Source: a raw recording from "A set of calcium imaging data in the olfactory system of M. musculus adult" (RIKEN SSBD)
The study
The authors use in vivo two-photon GCaMP imaging at several stages of the adult mouse olfactory system, comparing activity during nasal airflow (natural breathing, artificial sniffing or continuous flow) and during odors at several dilutions.

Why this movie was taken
It is one of a series of short scans of the dorsal olfactory bulb in an anesthetized mouse, recording ongoing activity of mitral/tufted cell dendrites in glomeruli with GCaMP3 (brighter when calcium rises). This file is a full-field scan; others in the series are narrow, faster strips. No odor is listed; breathing mode and sniff times are unknown. Both panels show the same 509 x 509 µm field (1.99 µm per pixel). Left: fluorescence in gray, lightly smoothed. Right: dF/F, 5 µm blur; black no change, red to yellow to white increase, blue to cyan decrease. Only 3 frames, 0.429 s apart (0.0 to 0.9 s), no printed clock. The baseline is the mean of these same frames, so colors are relative to one another, not to a resting level. Sniffs are not resolved, flicker or banding may be aliasing, and motion and bleaching are uncorrected.

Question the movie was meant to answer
Without a listed odor, does the dendritic calcium signal vary across the field and between frames, and if so, where?

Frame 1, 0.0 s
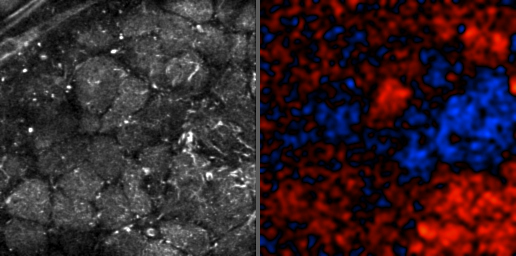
The dendritic tufts of mitral and tufted cells fill the glomeruli, seen here as rounded domains tens of micrometers to about 100 µm across. Darker seams between them probably hold unlabelled juxtaglomerular cells and glia. Each glomerulus normally collects axons from sensory neurons expressing one odorant receptor. Their glutamate depolarizes the tufts, calcium enters and GCaMP3 brightens, while local inhibitory neurons restrain the response. Sensory neurons also respond mechanically to airflow, so breathing without odor can drive the bulb [PMC5179112]. This scan asks whether ongoing calcium differs among glomeruli with no odor listed.

The tufts are already unevenly active relative to their own three-frame mean. One compact glomerulus, the smaller of a touching pair, is above its mean, while a broad neighboring territory rich in bright dendritic processes is below its own. Glomeruli on both sides of that territory, scanned before and after it, are high. Because the compact glomerulus and the low territory share scan lines, row timing alone cannot explain their opposite signs; sniff-coupled input arriving at different phases, or local inhibition, could. The broad zones are different: the late high group is read nearly 0.2 s after the low territory. Companion strips from this dataset show a steady rhythm near 2.8 Hz, probably breathing, and 0.2 s is about half of such a cycle, so one shared rhythm could paint both signs. Static brightness mainly reflects indicator content and resting calcium, and one frame cannot show whether any tuft is rising or falling.

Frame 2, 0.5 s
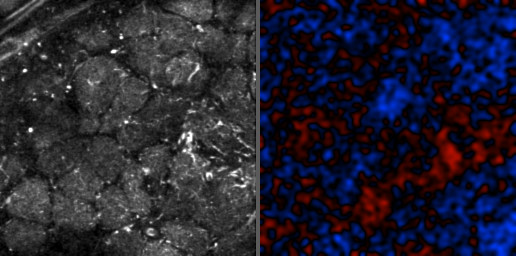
Glomeruli switch between higher and lower calcium within one frame interval. Calcium falls in the mitral/tufted tufts of the compact glomerulus, which goes from above to below its mean and dims by more than a tenth, while its larger partner on the same scan lines stays flat. The high groups on both sides of the low territory fall too. Most of the low territory rises to about its mean, although its earliest-scanned glomerulus stays slightly below. The strip beside the brightest dendritic processes climbs well above its own mean, and so does a separate glomerulus on later lines that had been near its mean.

Glomerular outlines stay in register, so gross movement cannot explain the swap, although a small focus shift could add signal near those bright processes. Opposite changes on shared scan lines also argue against a uniform brightness change or bleaching. Probably sensory input or local inhibition reaches the compact glomerulus and the territory at different sniff phases, with falling calcium reflecting extrusion and GCaMP3 decay once excitation wanes. If these tufts follow the roughly 2.8 Hz rhythm of the companion strips, little more than one cycle passes between frames, and each frame samples it at a slightly later phase. "Below mean" need not mean below rest or inhibited, because the baseline includes the earlier high frame.

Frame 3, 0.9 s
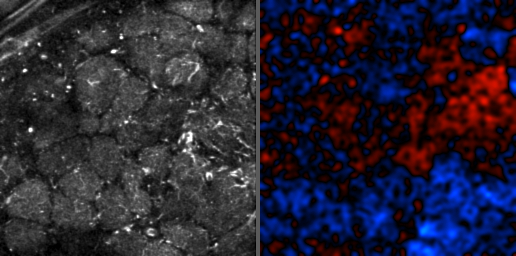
Calcium keeps rising in mitral/tufted tufts across most of the initially low territory, which now sits clearly above its mean. The rise is largest in an early-scanned glomerulus beyond the bright processes, which had lagged and is now about a tenth brighter. The strip beside the brightest processes has instead passed its peak and falls back to about its mean or below, as does the separate glomerulus that was raised at 0.5 s. The late-scanned opposite group, high at first, mostly falls further below its mean, while the early-scanned one stays low. The compact glomerulus remains below its mean with no clear second rise.

The border between high and low partly follows glomerular outlines: one glomerulus stays high while its immediate neighbor, which had been partly raised at 0.5 s, drops below. The split persists on the scan lines they share, which favors separate input or local inhibition per glomerulus. Elsewhere, the decline spans many late-scanned glomeruli, and one breathing-like rhythm read at different moments down the field could produce those broad zones.

Bleaching cannot explain the rise, but slow focus drift could add to it. Ongoing calcium therefore appears to vary by glomerulus with no odor listed, probably driven by airflow or spontaneous activity, but three samples cannot establish a rhythm.

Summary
Mitral and tufted cells send apical tufts into glomeruli, where each normally receives sensory axons tuned to one odorant receptor. Glutamate from those axons depolarizes the tufts and calcium enters, while local interneurons limit the response. GCaMP3 reports the slow calcium outcome rather than individual spikes.

At 0.0 s, a compact glomerulus and several glomeruli on two sides of a broad territory were above their own three-frame means, while that territory was below. By 0.5 s the compact glomerulus had fallen below its mean and most of the territory had risen to about its mean, with an early peak beside the brightest processes. By 0.9 s most of the territory was clearly high, that early-peaking strip had fallen back, most of the group on its late-scanned side was lower still, and the compact glomerulus remained slightly low. Glomerular outlines stayed in place throughout. Two explanations probably combine. Between tufts on the same scan lines, input at different breathing phases, shaped by local inhibition, is likely. Between the broad zones, a single rhythm read at different moments down the field could be enough: companion strips beat near 2.8 Hz, and the zones are read about half such a cycle apart. The three-frame baseline forces every early high to be balanced by later lows, so it cannot reveal true rest, excitation or inhibition.

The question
Partly. The signal varies across the field and between frames with no odor listed. The clearest places are the compact glomerulus (high at 0.0 s, low at 0.5 s), the broad territory around the bright processes (low at 0.0 s, mostly high at 0.9 s) and the late-scanned group next to it (high at 0.0 s, low at 0.9 s). Opposite signs on shared lines, with some borders following glomeruli, show local differences that neither uniform bleaching nor row timing explains. The broad early-to-late bands are weaker evidence of spatial difference, because row timing could create much of them. Weak speckle elsewhere is probably noise. Three frames cannot establish rhythm, link changes to sniffs, or exclude focus drift in the broad zones.

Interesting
1. Touching glomeruli behave differently: the compact one swings strongly while its larger partner, on the same lines, stays within about 1% of its mean. Their receptor inputs probably differ in airflow sensitivity. Confidence is high for the difference, low for its cause. Fast strip scans across both, with recorded breathing and then naris closure, would test it.

2. Several neighboring glomeruli rise together across the broad territory, and a weaker patch near the touching pair also goes from low to high. Shared sniff phase or interglomerular inhibition could group them, but so could being read at similar moments of a common rhythm. Confidence is low, because focus drift or blood-volume changes could also mimic it. Repeating the scan with the field rotated by 90 degrees would separate row timing from anatomy; a calcium-insensitive second fluorophore and then local GABA-receptor block would test the rest.

3. Bright processes are not uniformly steady. Within the territory and the late-scanned group they change by about as large a fraction as the dim tufts around them, whereas a band of bright processes between those zones hardly changes. Only their brightest cores look constant everywhere, where the display is near its ceiling. Live labelled dendrites sharing their glomerulus's calcium would explain the changing ones, although focus drift could too; autofluorescence or high resting calcium could explain the steady ones. Confidence is moderate for the appearance, low for the cause. Spectral imaging, z-stacks and odor stimulation would show which structures are labelled, healthy dendrites.

